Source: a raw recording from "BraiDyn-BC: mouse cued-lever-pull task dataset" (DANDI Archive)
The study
The collection pairs wide-field calcium imaging of the dorsal cortex with behavioural measurements while 25 water-restricted, head-fixed mice learn, over 15 sessions, to pull a lever with the right forelimb after a tone for water. The same mice were also imaged at rest and, after training, under anaesthesia during sensory stimulation.

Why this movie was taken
It is a resting-state recording made after training day 7, with the mouse awake and satiated; the lever was free, with no tones or rewards. Male VGluT1-Cre::Ai162 mouse VG1-GC#60, 117 days old, GCaMP6s in excitatory neurons, imaged through the intact skull; signals are population activity, not single cells. Left panel: blue-excited fluorescence, fixed contrast. Right panel: blue minus violet dF/F (brighter = more active; reduces blood-flow signals, some remain on vessels), relative to each pixel's 25th percentile in this clip, from -4.3% (black) to +22.0% (white). Olfactory bulbs at top, visual cortex at bottom, left hemisphere on the left. The clip is a 59.4 s excerpt, nine raw frames averaged per frame, about 0.3 s apart; no spatial scale. Lever pulls: 8.3, 22.7-25.0, 25.4, 33.1, 54.7 s; no licks detected. Load-sensor body movement was highest at about 22-26 s. Not chosen for its content; it may be uneventful.

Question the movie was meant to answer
How does activity across the dorsal cortex vary over time at rest, and does it relate to spontaneous movement?

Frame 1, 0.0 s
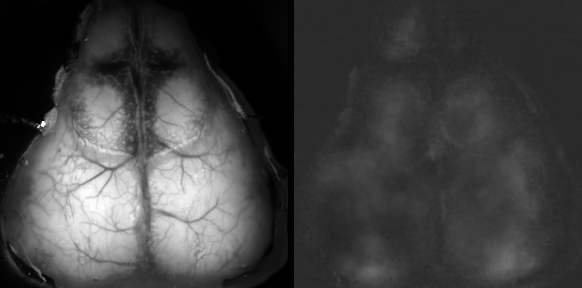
The excitatory neurons of the dorsal cortex carry GCaMP6s, which brightens when spiking and synaptic drive let calcium in, so each patch reports the summed activity of many neurons and their processes, weighted toward the upper layers. The view runs from the olfactory bulbs through frontal motor and somatosensory areas to retrosplenial cortex at the midline and visual cortex at the back. Callosal fibres and shared thalamic and neuromodulatory input normally couple matching areas of the two hemispheres. In other awake mice, movement and arousal account for much of the spontaneous cortical activity; this clip asks whether that holds for a sated animal with no task to perform. GCaMP6s decays over roughly a second, so brief bursts will look smeared.

At this moment the cortex is in a low-activity but not silent state. Most areas sit near their own baseline, while posterior visual cortex is modestly active on both sides, with weaker activity in both frontal areas, right lateral cortex and the left olfactory bulb. The roughly paired visual patches fit coupled spontaneous activity, though one frame cannot show its timing. No lever pull is recorded until 8.3 s. The faint midline streak probably reflects residual vascular signal rather than neurons.

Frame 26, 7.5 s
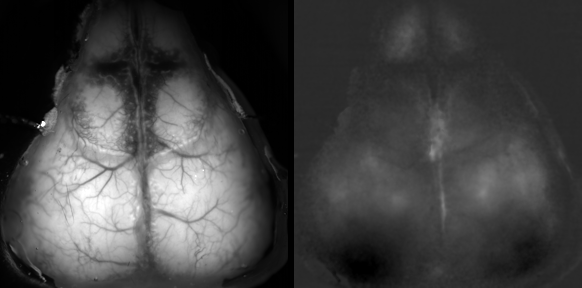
The resting cortex passes through two bursts before settling into a bilateral somatosensory pattern with visual cortex deeply quiet. By 3.6-3.9 s matching parietal patches, probably around the hindlimb and trunk areas, rise together to about 8% on the left and 9% on the right, while lateral frontal cortex dips on both sides. As they fade, medial and lateral frontal cortex brighten together by 5.4 s, and visual cortex follows at 5.7 s, chiefly on the left. Visual cortex then drops below baseline on both sides by 6.6 s, so its dip follows a burst. At 7.5 s it is still low, most deeply on the left, while somatosensory activity is growing again and reaches laterally, probably into barrel cortex. Callosal coupling or shared thalamic drive could synchronise the hemispheres; the visual dip could reflect less excitatory drive or more inhibition.

The first burst precedes the 8.3 s pull by almost 5 s and the load sensor then averages half its session mean, so neither the pull nor a large body movement explains it. Whisking, a small postural shift or internally generated activity might. In mice pulling a lever for water, limb cortex carried information about the next pull seconds ahead (PMC9671502), but one instance here cannot show preparation. The midline signal strengthens and persists as the patches fade, following the sinus and its branches, which supports a vascular residue.

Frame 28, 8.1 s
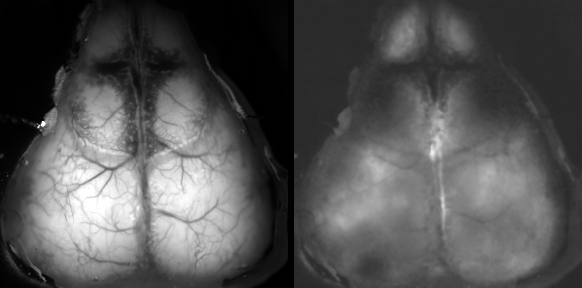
The excitatory cortex shifts within about 0.6 s from a local somatosensory pattern to broad, bilateral activity. Somatosensory areas on both sides intensify by 7.8 s. On the left, a patch probably near limb cortex and a lateral band, probably barrel cortex, stand out by 8.1 s. Right visual cortex recovers from its dip to above baseline, while a left posterior spot lags. Medial frontal cortex rises modestly, but anterolateral frontal cortex stays low, so this is not a uniform brain-wide increase. Both olfactory bulbs also brighten strongly, perhaps through faster sniffing, though breathing is not shown here.

The spread is under way before the 8.3 s pull, so feedback from the pull cannot have started it. In other awake mice, arousal and whisking or postural movement recruit similarly broad networks; either, or movement preparation, could contribute. Slight brightening at the non-neural left edge suggests a small motion or optical contribution, but the regional differences favour mainly neural activity.

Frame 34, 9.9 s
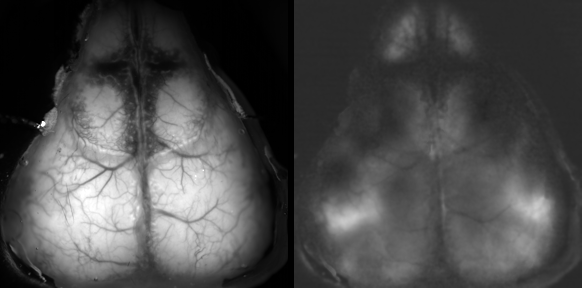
The cortex narrows from broad recruitment to paired activity probably centred on barrel cortex, where whisker input arrives. The left focus strengthens by 8.7 s and peaks near 9.0 s. The right emerges more slowly from diffuse lateral and visual activity and is sharply defined by 9.6 s. Meanwhile limb and trunk areas and visual cortex fade, and cortex just in front of the left focus darkens. The right focus's late sharpening suggests continuing excitatory drive rather than only slow GCaMP6s decay; local inhibition may help confine it.

The pull at 8.3 s coincides with a modest forelimb response. Probable left forelimb cortex, contralateral to the pulling limb, climbs from about 9% at 7.8 s to almost 14% at 8.4-8.7 s, where it leads its right counterpart by about 2.5 points, and then fades. Much of that rise precedes the pull, so preparation or general arousal contributes as well as feedback. Whisking or whisker contact accompanying the movement is a plausible driver of the barrel foci, but whiskers are not shown. The olfactory bulbs stay active until about 9.3 s, then weaken, compatible with a passing sniffing bout. The midline streak collapses by 8.7 s as left barrel activity grows, further separating it from the cortical signal.

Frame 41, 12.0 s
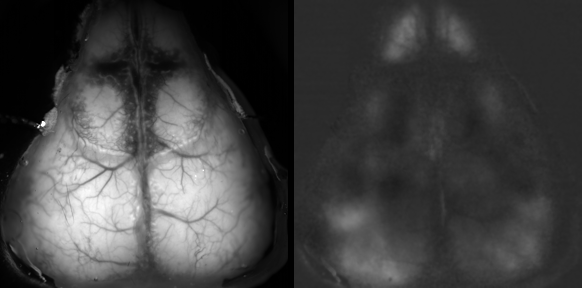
The excitatory cortex comes down from its broad active state, and the barrel-centred pair decays asymmetrically. The right focus has been fading since about 9.6 s and nearly merges with surrounding activity by 12.0 s. At 10.2 s the two foci are about equally strong, but the left then levels off and brightens slightly near 11.1 s, and at 12.0 s it still carries about twice the signal of the right. Its drive therefore probably lasted longer. The slow decline is compatible with falling whisker-related input plus GCaMP6s decay.

Other areas follow their own timing. Left posterior visual cortex brightens by 10.5 s and remains active as medial frontal and parietal cortex fade. Between 11.7 and 12.0 s those areas drop quickly, while anterolateral frontal cortex, low until now, rises modestly on both sides. Lateral frontal cortex also dipped during the 3.6 s parietal burst, hinting at opposed networks, though two instances prove little.

The olfactory bulbs dim at 10.2 s, then climb to a peak around 11.4-11.7 s, so their earlier fading was not the end of an isolated bout. No pull occurs here and body movement falls below its session mean, so these shifts need no lever movement; unrecorded whisking or sniffing could still contribute.

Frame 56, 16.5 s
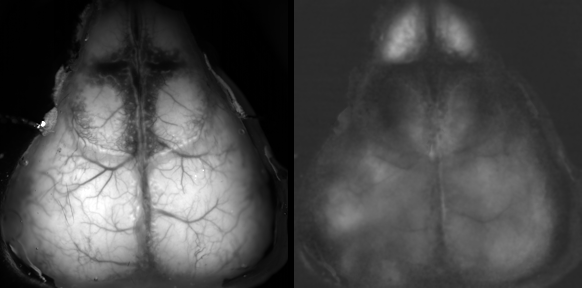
The excitatory cortex swings from a frontal-dominated state to broad posterior recruitment as the body begins to move. By 12.6 s anterolateral frontal cortex rises on both sides, with the mouse almost still, while parietal cortex falls, most deeply on the left. That parietal dip is small and appears only after the blood-flow subtraction, so it is weak evidence for suppression. As the frontal activity fades, visual cortex splits: the left stays bright through 14.4 s while the right drops below baseline. Callosal coupling is therefore not obligatory; unequal input or local inhibition could separate the hemispheres.

After a lull at 15.0 s, lateral somatosensory areas rise together by 15.6 s. By 16.5 s activity spans both hemispheres, with a strong left barrel focus, recovered right visual cortex and active medial frontal cortex, while anterolateral frontal cortex is low again. This resembles the 8.1 s pattern. No pull occurs, but the load sensor averages about twice its session mean over 16-18 s, so a body movement without a pull, with any arousal or whisking that came with it, is the likeliest drive.

The olfactory bulbs collapse within 0.6 s and rebound with the spread. Cortical areas in this mouse's other recordings can lose signal about as fast, so the drop does not by itself argue against changed sniffing.

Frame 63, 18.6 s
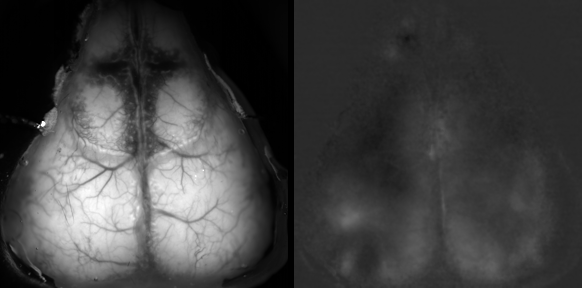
The excitatory cortex peaks and then leaves its broad active state, shrinking again to a barrel-centred remnant. Right visual cortex surges by 16.8 s while somatosensory areas stay active on both sides. Its activity then fades, slowly until 17.4 s and clearly by 18.0 s, when the left barrel focus still stands out strongly. Broad recruitment followed by a lingering barrel focus also occurred after 8.1 s, but this time right lateral cortex keeps only a weak band. Input to left barrel cortex, perhaps from whisking, probably outlasts the shared drive.

The timing follows body movement: the load sensor averages nearly twice its session mean over 16-18 s and falls to a fifth of it afterwards. This is a movement bout without a lever pull, so the broad pattern does not depend on pulling but probably does go with moving. By 18.6 s left parietal and lateral frontal cortex are near or below baseline, while medial posterior cortex remains weakly active on both sides. The left parietal dip begins near 18.3 s, so withdrawn excitation or local inhibition is likelier than a uniform shutdown.

The olfactory bulbs, bright throughout the bout, lose nearly all their signal between 18.0 and 18.6 s, consistent with sniffing that accompanies movement, although breathing is not recorded.

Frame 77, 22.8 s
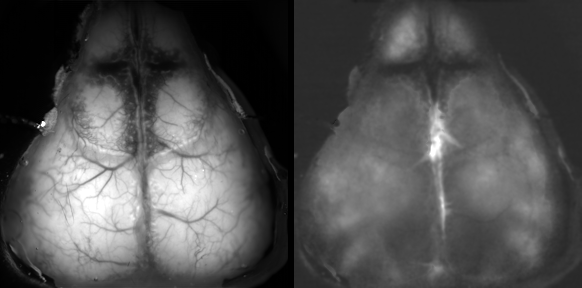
The excitatory cortex passes from a paired frontal state into broad recruitment as the mouse begins its strongest movement. By 19.2 s, with the body nearly still again, anterolateral frontal areas rise together while left parietal cortex and both olfactory bulbs dip. As near 12.6 s, the frontal state comes a few seconds after broad recruitment and during stillness. These areas resemble oral-motor cortex, but no licks are detected.

The frontal pair fades by 20.7 s while lateral foci, probably barrel cortex, persist on both sides and right posterior visual cortex falls below baseline. The bulbs rise by 21.3 s, then right parietal and lateral cortex strengthen by 22.2 s, before the 22.7 s pull but around the onset of body movement. By 22.8 s somatosensory and frontal areas are active bilaterally, favouring arousal or whole-body feedback over a forelimb-specific command.

The sinus and its branches flare within 0.6 s, so a vascular change probably adds to this surge, although the brain itself hardly shifts sideways.

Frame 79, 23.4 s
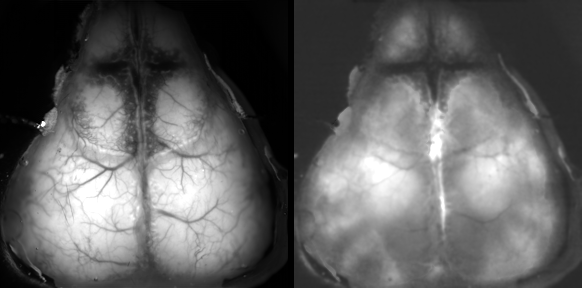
The excitatory cortex now concentrates its movement-related response in the limb and trunk somatosensory areas. Paired patches sharpen by 23.1 s and strengthen steeply by 23.4 s. The left patch has its brightest focus at its front edge, probably in forelimb cortex, opposite the right limb that has held the lever pull since 22.7 s. The right patch is rounder and more even, and its forelimb part lags the left by almost 5 points. A forelimb component therefore seems to join the whole-body or arousal drive I favoured earlier. This focus follows pull onset by under a second, so GCaMP6s cannot separate motor command from touch and proprioceptive feedback.

Frontal and lateral somatosensory cortex also rise, with anterolateral frontal cortex near 10% on both sides, while retrosplenial cortex increases less and the olfactory bulbs dim slightly, so the drive is selective. The sinus branches lose their bright signal as the patches grow, and the left forelimb focus is already up by about 18% before blood-flow correction, so it is not a vascular or correction artefact.

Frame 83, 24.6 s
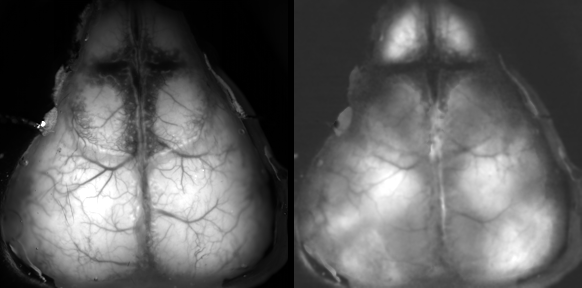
The excitatory cortex keeps its limb and trunk response while recruiting visual cortex on both sides, more strongly on the right. The paired somatosensory patches peak around 24.0 s. The left one fills in behind its front-edge focus, probably toward hindlimb and trunk cortex, then begins to contract while the lever is still held. The forelimb contribution I proposed thus does not stay dominant through the hold; whole-body movement or postural feedback fits the wider pattern better, and the load sensor reads about four times its session mean here.

Visual cortex climbs from 23.4 to 24.6 s: averaged over each area the two sides gain about equally, but the right focus is brighter, near 20% against 15% on the left. In other awake mice, movement and arousal raise visual activity; the stronger right focus suggests some additional unequal input, perhaps from the left eye or eye movement. Anterolateral frontal and lateral somatosensory cortex meanwhile fade, so activity is redistributing rather than rising everywhere.

Both olfactory bulbs brighten strongly by 24.0 s and stay high, perhaps with sniffing. The sinus signal drops, partly rebounds and drops again, without matching the visual surge.

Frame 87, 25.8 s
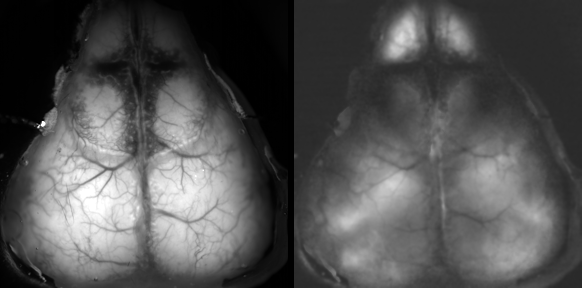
The excitatory cortex winds down its movement response and shifts toward the barrel-centred state seen after the earlier broad activations. The limb and trunk patches hold until 24.9 s, then fade on both sides, with a clear drop by 25.2 s as the long pull ends. The gradual decline fits withdrawn input plus GCaMP6s decay. The brief pull at 25.4 s brings no new rise in left forelimb cortex, weakening any fixed link between lever movement and a forelimb burst, although a small response could hide in the decay.

Right visual cortex peaks at 24.9 s and also fades, while a left posterior visual focus persists. Lateral bands, probably barrel cortex, come to stand out because they fade more slowly than the limb patches: the left by 25.2 s, the right by 25.5 s. Continued whisking, or body movement that is still high, could sustain them. Anterolateral frontal cortex falls nearly to baseline, but with somatosensory activity falling too, this is not simple frontal-posterior opposition. The olfactory bulbs stay high, so they outlast the limb response.

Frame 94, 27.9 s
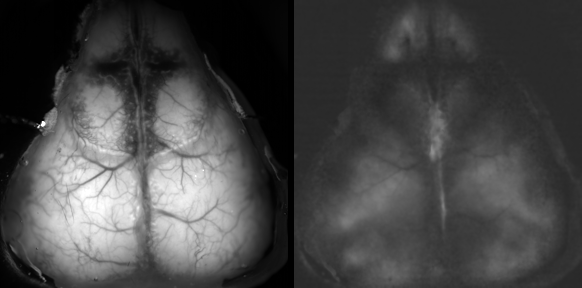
The excitatory cortex returns toward its quiet state as the movement episode dies away. Barrel-centred activity stays distinct into the tail of the movement: the right focus stands out most at 26.1 s and the left through 26.4 s. Both then fade with the limb, trunk and visual patches, leaving only diffuse bilateral somatosensory activity by 27.9 s. The load sensor still averages its session mean over 26-28 s, and somatosensory cortex briefly rebounds at 27.3 s, so continuing small movements, whisking or arousal may prolong the decline; GCaMP6s decay adds to it.

Around 27.0 s, small lateral areas in front of barrel cortex, perhaps face cortex, dip on both sides and soon recover, the right first. Shared inhibition or a brief loss of input could cause this, though it is short enough for caution.

The olfactory bulbs stay strong until 26.4 s, then lose most of their signal by 27.0 s, faster than cortex, perhaps as sniffing stops. The midline sinus brightens as cortex fades, supporting a vascular origin.

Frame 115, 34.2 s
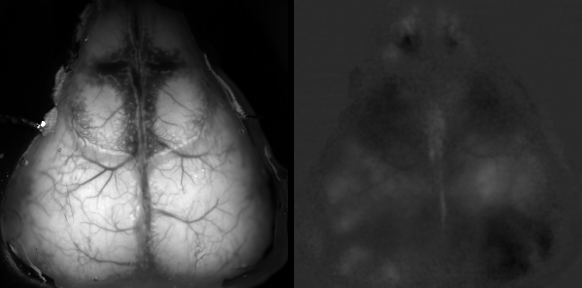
The excitatory cortex runs through a frontal state, a quiet phase, another broad recruitment and a rapid collapse. By 30.0 s, anterolateral frontal areas are strongly active on both sides, for the third time a few seconds after a broad movement-related state and with the body nearly still, suggesting a recurring sequence. Small posterior visual foci accompany them and parietal cortex stays slightly above baseline, so frontal-posterior opposition is at best partial. Frontal activity fades by 31.2 s while the right visual focus persists. By 32.1 s much of the lateral visual cortex is below baseline, and parietal cortex is rising weakly on both sides.

By 32.7-33.0 s, somatosensory cortex, right visual cortex and the olfactory bulbs are active, as body movement nears twice its session mean. The rise starts before the 33.1 s pull, so pull feedback cannot have begun it. Probable left forelimb cortex leads its right counterpart by about 3 points at 33.0-33.3 s, as in the earlier pulls at 8.3 and 22.7 s, so a forelimb command or its feedback probably adds to the general drive. That lead has gone by 33.9 s; by 34.2 s the remaining parietal patch is stronger on the right. Frontal and right visual cortex fall below baseline, probably through withdrawn excitation or inhibition, though residual blood-volume signal could deepen the dip.

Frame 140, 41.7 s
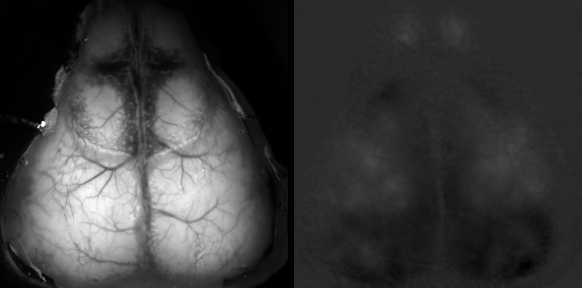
Visual cortex takes over: the right side swings from its dip at 34.2 s to its strongest focus so far by 35.4 s, slightly above its response during the big movement, while the left shows only a small lateral posterior focus. No pull occurs and the load sensor is low, so lever movement is not needed. Left-eye input, an eye movement or a spontaneous burst could drive it.

By 36.6 s right visual activity has shrunk to a posterior-lateral rim, perhaps higher visual areas, while anterolateral frontal cortex is active on both sides. This fourth paired frontal episode in a still phase again comes a few seconds after a movement bout, but it overlaps the visual surge, weakening strict frontal-posterior opposition.

Frontal activity then fades, and at 38.7 s visual cortex bursts on both sides at once, to about 7-8% within one averaged frame. The burst is largely gone by 39.3 s and turns into a deep bilateral trough by 39.6-39.9 s, partly recovered by 41.7 s. It occurs in stillness and is equally large before blood-flow correction, so shared thalamic, arousal-related or visual input is likelier than blood flow. Because the trough follows a burst on both sides, recruited inhibition, adaptation or withdrawn excitation are all plausible. Only diffuse somatosensory activity and modest bulb signal remain, a quiet state.

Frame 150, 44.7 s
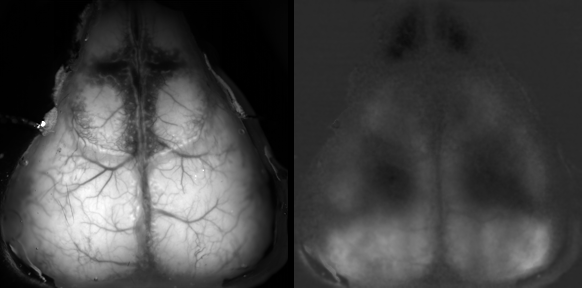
The visual cortex breaks the quiet state with a strong, nearly synchronous activation of both hemispheres, repeating the paired burst of 38.7 s. Until 44.1 s activity stays weak and patchy: diffuse somatosensory signal, small posterior visual foci, and faint paired retrosplenial bands by 43.8 s. Parts of visual cortex are still below baseline at 44.1 s, yet by 44.7 s both sides are brightly active, most intensely at the right lateral edge. Unlike the mainly right-sided surge at 35.4 s, this suggests shared drive, perhaps a change in visual input, arousal or spontaneous thalamocortical activity. No pull occurs and the load sensor is far below its session mean, so gross movement is not required.

The middle of limb and trunk cortex falls slightly below baseline on both sides at the same time, while anterolateral frontal cortex rises modestly. Withdrawn excitation or inhibition could cause the dip, with some residual blood-volume signal. The olfactory bulbs drop below baseline by 44.1 s, before the visual surge. The visual burst is just as large before blood-flow correction and the brain does not shift in the plane, which favours calcium activity over motion or blood flow.

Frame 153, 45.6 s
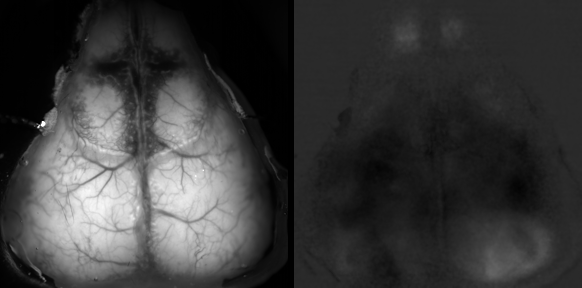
The visual cortex loses its paired activation almost at once, and activity becomes lopsided again. Both sides dim sharply by 45.0 s; the left then fades to near or below baseline, while the right partly recovers at 45.3 s and by 45.6 s has drawn back to a posterior focus and lateral rim, perhaps primary visual cortex bordering higher visual areas. A similar remnant followed the 35.4 s surge, so right visual cortex probably receives extra, longer-lasting input. The initial drop is fast for GCaMP6s, but the burst appears equally in the fluorescence before blood-flow correction, so a brief shared neural drive that is quickly withdrawn, perhaps with inhibition, remains the best reading.

The parietal dip spreads into lateral somatosensory, medial frontal and retrosplenial cortex, deepest in right lateral cortex, as anterolateral frontal activity fades. Widespread loss of excitation or inhibition is plausible, with possible blood-volume residue. The olfactory bulbs flip from below to above baseline within 0.3 s, a rise GCaMP6s can follow if sniffing changes. No pull accompanies this and the body is nearly still.

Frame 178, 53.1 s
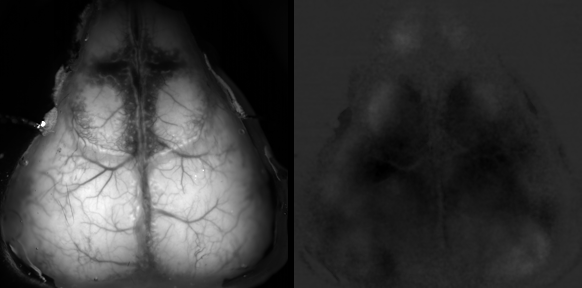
The visual cortex repeats its paired activation, a short body movement recruits somatosensory cortex, and then another frontal state comes and goes. At 46.8 s both visual areas are strongly active while limb and trunk cortex sits below baseline on both sides. This near-repeats the 44.7 s pattern, with similar area boundaries and the body still, so shared thalamic or arousal-related drive is likely. Withdrawn excitation or inhibition could cause the parietal dip, but more than half its depth comes from the blood-flow subtraction.

Over 48-50 s the load sensor rises above its session mean without a pull. Limb and trunk cortex climbs from below baseline to 3-4% by 48.6 s, and the olfactory bulbs brighten strongly, as in earlier movement bouts. By 49.2 s right visual cortex has the strongest focus, again suggesting extra unilateral input.

Anterolateral frontal cortex then rises on both sides in stillness and peaks at 51.9 s, with parietal cortex near baseline, so frontal-parietal opposition is not fixed. Visual cortex bursts once more at 52.2 s, on both sides but more on the left, and most activity fades by 53.1 s, before the 54.7 s pull. The bulbs dip at 51.9 s, as they did during the 19.2 s frontal episode; changing respiratory state could explain this.

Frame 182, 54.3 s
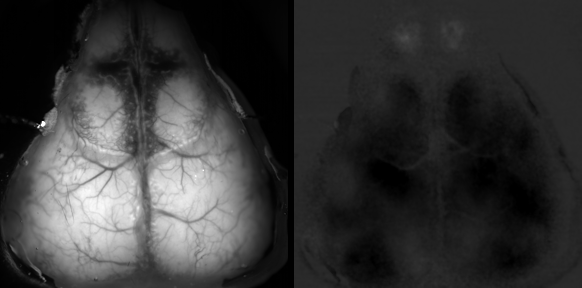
The visual cortex fires another paired burst and then falls below baseline on both sides before the 54.7 s pull. Both hemispheres jump together by 53.4 s, stay bright through 53.7 s, are back to baseline by 54.0 s and below it by 54.3 s, much as after the 38.7 s burst. Shared thalamic, arousal-related or visual drive remains likely, and pull feedback is excluded. This is the fifth such paired burst since 38.7 s, all of them while the body is nearly still. This time the right side does not outlast the left, so the extra right-sided input I inferred earlier is not a constant feature. The fall is fast for GCaMP6s, but it appears in the fluorescence before blood-flow correction too, so withdrawn excitation or inhibition is likelier than blood flow.

Parietal cortex is low on both sides during the burst, as at 44.7 and 46.8 s, but the dip outlasts it and deepens into right lateral cortex. Before correction the dip is only about 1-2%, so part of its depth depends on the blood-volume estimate. Anterolateral frontal activity fades, as does a brief left lateral focus. The olfactory bulbs dim at 53.4 s, then recover slightly as visual cortex falls.

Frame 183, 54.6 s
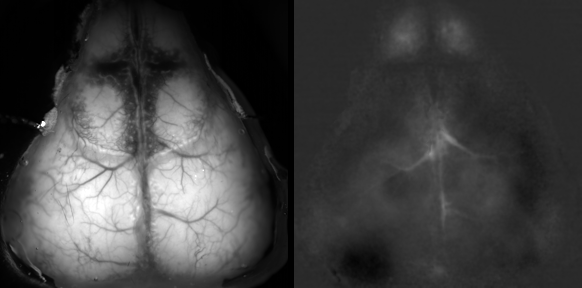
The excitatory cortex is released from its widespread low around the 54.7 s pull. Within about 0.3 s, limb, trunk and medial frontal cortex rise from below baseline to slightly above it on both sides, and right visual cortex recovers too. Left posterior visual cortex stays deeply below baseline, and right lateral cortex and a small left parietal patch remain low, so inhibition or missing input probably persists locally. Body movement rises above its session mean in this period, so returning arousal drive, movement preparation or early feedback could explain the broad rise. Left forelimb cortex leads the right only slightly, and this averaged frame spans the pull, so preparation cannot be separated from its earliest effects.

The midline sinus and its branches flare with the rise, as they did near the 22.7 s pull, a vascular signal that follows the vessels. The rise in the cortex beside them is at least as large before blood-flow correction, so it is not made by the subtraction. Both olfactory bulbs also brighten strongly, compatible with sniffing during movement. The preceding parietal dip was much shallower before correction, so its depth is less certain than this recovery.

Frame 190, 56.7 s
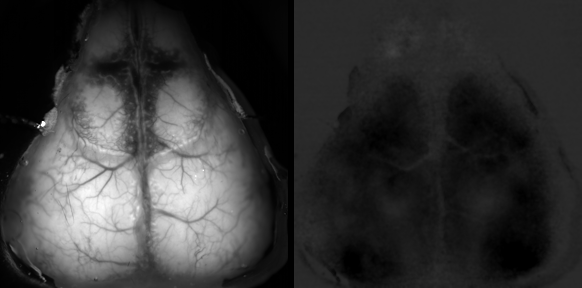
The excitatory cortex completes a brief, broad response around the 54.7 s pull, then falls into a widespread low. By 55.2 s limb, trunk and barrel areas are active on both sides with right visual cortex, while anterolateral frontal cortex stays low. A compact focus, probably left forelimb cortex, is clear about half a second after pull onset, leading the right side by more than 3 points. The same lead appeared around the pulls at 8.3, 22.7 and 33.1 s but not at 25.4 s, so forelimb command or feedback probably adds to the arousal or postural drive in most pulls.

By 55.8 s the response has gone. Paired parietal dips deepen by 56.1 s, most on the left, then ease as low signal spreads through frontal, lateral and right visual cortex by 56.7 s. Withdrawn excitation or inhibition could explain this, but before blood-flow correction parietal cortex is back at about baseline by 56.7 s, so some of the depth depends on the blood-volume estimate. The olfactory bulbs lose their signal by 56.1 s as movement subsides.

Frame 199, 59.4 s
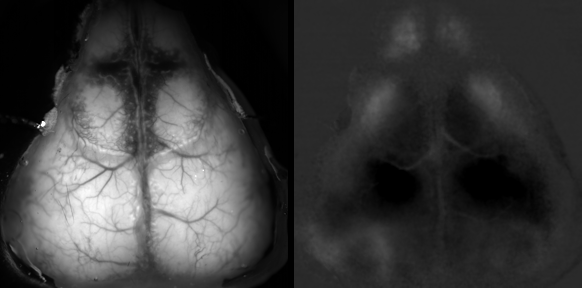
The excitatory cortex climbs out of its widespread low and ends the clip in another paired frontal state, with no pull after 54.7 s and the body still. By 57.6 s medial frontal and retrosplenial cortex recover to about baseline, with only mild parietal dips left. Limb and trunk cortex then drops steeply on both sides by 58.2 s, as anterolateral frontal areas begin to rise; the frontal pair peaks near 58.8 s, falls at 59.1 s and partly returns at 59.4 s. This is the clearest frontal-parietal opposition so far, but its depth is uncertain: by 59.4 s nearly all of the parietal dip comes from the blood-flow subtraction. Inhibition or withdrawn thalamic drive could lower parietal cortex while frontal areas gain input, perhaps oral-motor.

Visual cortex rises weakly along its outer rim, dips at 58.8 s, then partly recovers, more on the left. The olfactory bulbs are bright from 57.6 to 58.8 s without much body movement, so neither frontal bulb dips nor bulb brightening tied to movement is a strict rule.

Across the clip, every load-sensor bout comes with broad somatosensory activation, with or without a pull, whereas the paired frontal states and the brief visual bursts fall in still periods; unrecorded whisking, orofacial or eye movement remains possible there.

